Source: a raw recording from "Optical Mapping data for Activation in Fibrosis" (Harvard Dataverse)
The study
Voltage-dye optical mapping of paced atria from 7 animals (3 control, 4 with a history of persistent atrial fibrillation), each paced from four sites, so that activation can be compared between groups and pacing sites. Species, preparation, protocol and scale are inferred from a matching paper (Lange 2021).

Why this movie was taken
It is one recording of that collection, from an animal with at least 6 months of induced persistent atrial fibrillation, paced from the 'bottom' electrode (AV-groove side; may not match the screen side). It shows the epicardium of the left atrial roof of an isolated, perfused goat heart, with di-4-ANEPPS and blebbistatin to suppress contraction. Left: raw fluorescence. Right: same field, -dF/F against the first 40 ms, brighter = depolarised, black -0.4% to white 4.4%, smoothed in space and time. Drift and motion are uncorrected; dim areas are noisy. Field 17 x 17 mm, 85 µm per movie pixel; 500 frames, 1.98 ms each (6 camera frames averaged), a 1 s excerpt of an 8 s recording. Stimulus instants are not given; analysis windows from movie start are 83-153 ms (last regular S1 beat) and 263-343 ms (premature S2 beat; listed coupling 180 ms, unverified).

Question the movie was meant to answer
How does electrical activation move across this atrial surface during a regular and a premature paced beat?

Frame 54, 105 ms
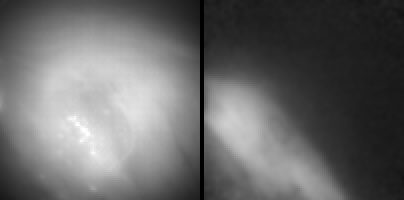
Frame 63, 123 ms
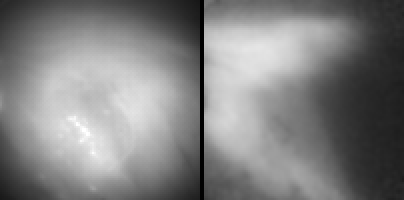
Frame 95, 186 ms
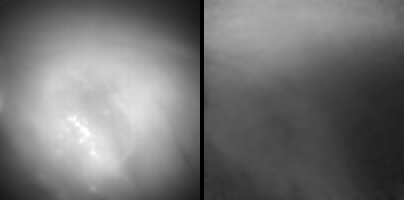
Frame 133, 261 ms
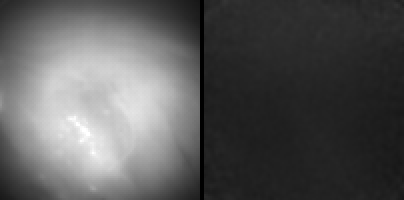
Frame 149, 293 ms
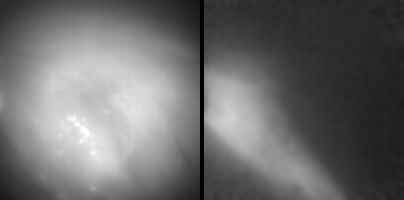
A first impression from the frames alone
The angle's response does not simply follow the preceding rest: beat three matches or exceeds S1. Seen: the angle fills to about half the band's signal in S1 and beat three, much less in S2, and intermediately in beat four. Earlier notes explain this by recovery. But if S1 ended a 500-600 ms train, it had more rest than beat three (about 300 ms), yet beat three's signal and extent are at least as large. Beat four also did better than S2 after a similarly short interval. Inference: the direction or shape of the arriving wave matters as well. Beats three and four reach the angle from both limb and band, so converging current could recruit poorly coupled muscle that a wave arriving mainly from the band drives less well.

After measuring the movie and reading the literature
Weak atrial zone follows rest; direction effect unresolved
In one goat heart, a weakly responding patch of atrium gave less signal after short rests and more after long ones, plus a small extra gain when the wave came from the other side, which could be true direction dependence or optical averaging because rest and direction changed together.

The test that would settle this, pacing at equal rest from both sides of the wedge, cannot be run: the animal's other pacing sites are unavailable, and in the four beats here rest and direction change together.

The first reader saw that a half-responding wedge between a band and a limb did better in the third beat than its rest should allow, and proposed that current converging from both sides recruits poorly coupled muscle. The ranking is real: 1.64% in S1, 0.91% in S2, 1.82% in beat 3, 1.33% in beat 4, noise near 0.01%, with beat 3 above S1 in 1199 of 1199 wedge pixels. S1 probably had more rest than beat 3: at least ~260-290 ms from the flat trace, 500-600 ms by protocol.

Most of it still follows rest. Beat 4 had 127 ms of diastole against 93 for S2 and 244 for beat 3. Referred to the band, S1 and beat 3 give 0.586 and 0.602, as expected of a levelled-off response, and the loss maps of S2 and beat 4 correlate at 0.97, suggesting a fixed weak zone.

A remainder stays. Beat 3 exceeds S1 in 24 of 24 normalisations, by 1-3% against the band and 7-8% against the limb. A simple recovery curve over-predicts S1. Against the near limb, rest dependence almost disappears. Spatial and temporal averaging could produce a gain of this size, since a slower wave blurs the peak: 3-7% by simulation; yet gain and upstroke sharpening are uncorrelated across pixels.

The reader's arrival pattern is largely right. Fronts reverse direction and cross faster, 0.3 to 0.8 m/s; in beats 3 and 4 limb and upper band fire almost together just before the wedge, though the lower band fires after it. Beat 3 converges more than S1 in 14 of 16 analysis settings; my first single-setting estimate suggested otherwise and is withdrawn. That this arrival recruits extra muscle is untested, as are fibrosis and coupling.

Spatially selective S2 loss recurs in 1 of 5 other movies (G19004), not in two other AF-history hearts or two controls. The source paper reports fixed slow areas growing with prematurity and direction-dependent block, not amplitude or later beats. Summation is known in cell cultures. The excerpt hides the beat before S1. Verdict: observation confirmed; saturating recovery plus blur is the likeliest account, but a small direction effect cannot be excluded.

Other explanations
1. Converging current recruits poorly coupled muscle (first reader): ~17%. For: directions reverse (mean 52 and 80 deg in S1/S2; -51 and -121 deg in beats 3/4) and apparent speed rises from 0.32-0.33 to 0.81-0.85 m/s. Upper band and limb fire 4-7 ms before the angle and within about 1 ms of each other in beats 3 and 4, whereas in S1/S2 the limb fires after it. Fronts converge more in beat 3 than S1 in 14 of 16 smoothing/region settings and more in beat 4 than S2 in 13 of 16. My first estimate showing equal convergence for S1 and beat 3 (-0.33 vs -0.36 per mm) was not robust. Against: the lower band fires AFTER the angle in beats 3/4, so only part of the band contributes; the added response beyond the band is 1-3%; more rest alone can explain beat 4 over S2. The arrival pattern is seen; its effect on recruitment is untested.
2. Direction dependence without convergence (fibre axis, layers): ~20% as a minor modulator; not separable here.
3. Optical/temporal averaging: probably contributes, not sufficient alone. Smearing beat 3 to S1's rise lowers its peak 3-7%; 6-13% is needed in absolute terms. Lateral scatter alone gives 0.3-2.5%.
4. Scattered neighbour light only: rejected for the S2 loss at the sites modelled (predicted 0.94-1.4% vs observed 0.56-1.04%).
5. Short interval before S1: ~7%; observed lower bound only ~260-290 ms.
6. Drift, baseline choice, saturation: do not change the order.

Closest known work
Nearest: PMC8496790 (opened; source). Same preparation; slow areas fixed in place, growing with prematurity and dependent on pacing direction. Differs: conduction velocity, not signal amplitude; no post-S2 beats. Left as new: only the beat-by-beat amplitude of one weak zone in one heart.
PMC10198565 (opened, passages): two converging inputs overcome block in patterned rat myocyte cultures; same idea as the first reader's, different preparation.
PMC6062105 (opened, passages): wave merging raises speed and safety factor in patterned cells.
PMC4400155 (opened, passages): optical upstroke length depends on wave direction and scattering in rabbit heart.
PMC11122149 (opened, passages): electrogram voltage falls with rate and varies with pacing site in healthy pigs.
PMC4886689, PMC3817246, PMC5874259 (not opened; abstract openings only): passive spread across scar, source-sink effects.

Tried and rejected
Neighbour-light mixture (cannot give the S2 loss). Lateral scatter model (too small). Temporal smear (about a quarter to a half of the absolute gain; no pixelwise link, r = 0.05). Three-parameter recovery fits pass through three points by construction, so they do not test the model, and they over-predict S1. My own initial claim that the front is no more converging in beat 3 than in S1 was withdrawn after varying smoothing and region. Alternative baselines, masks and references. Other pacing sites of this animal: unavailable.

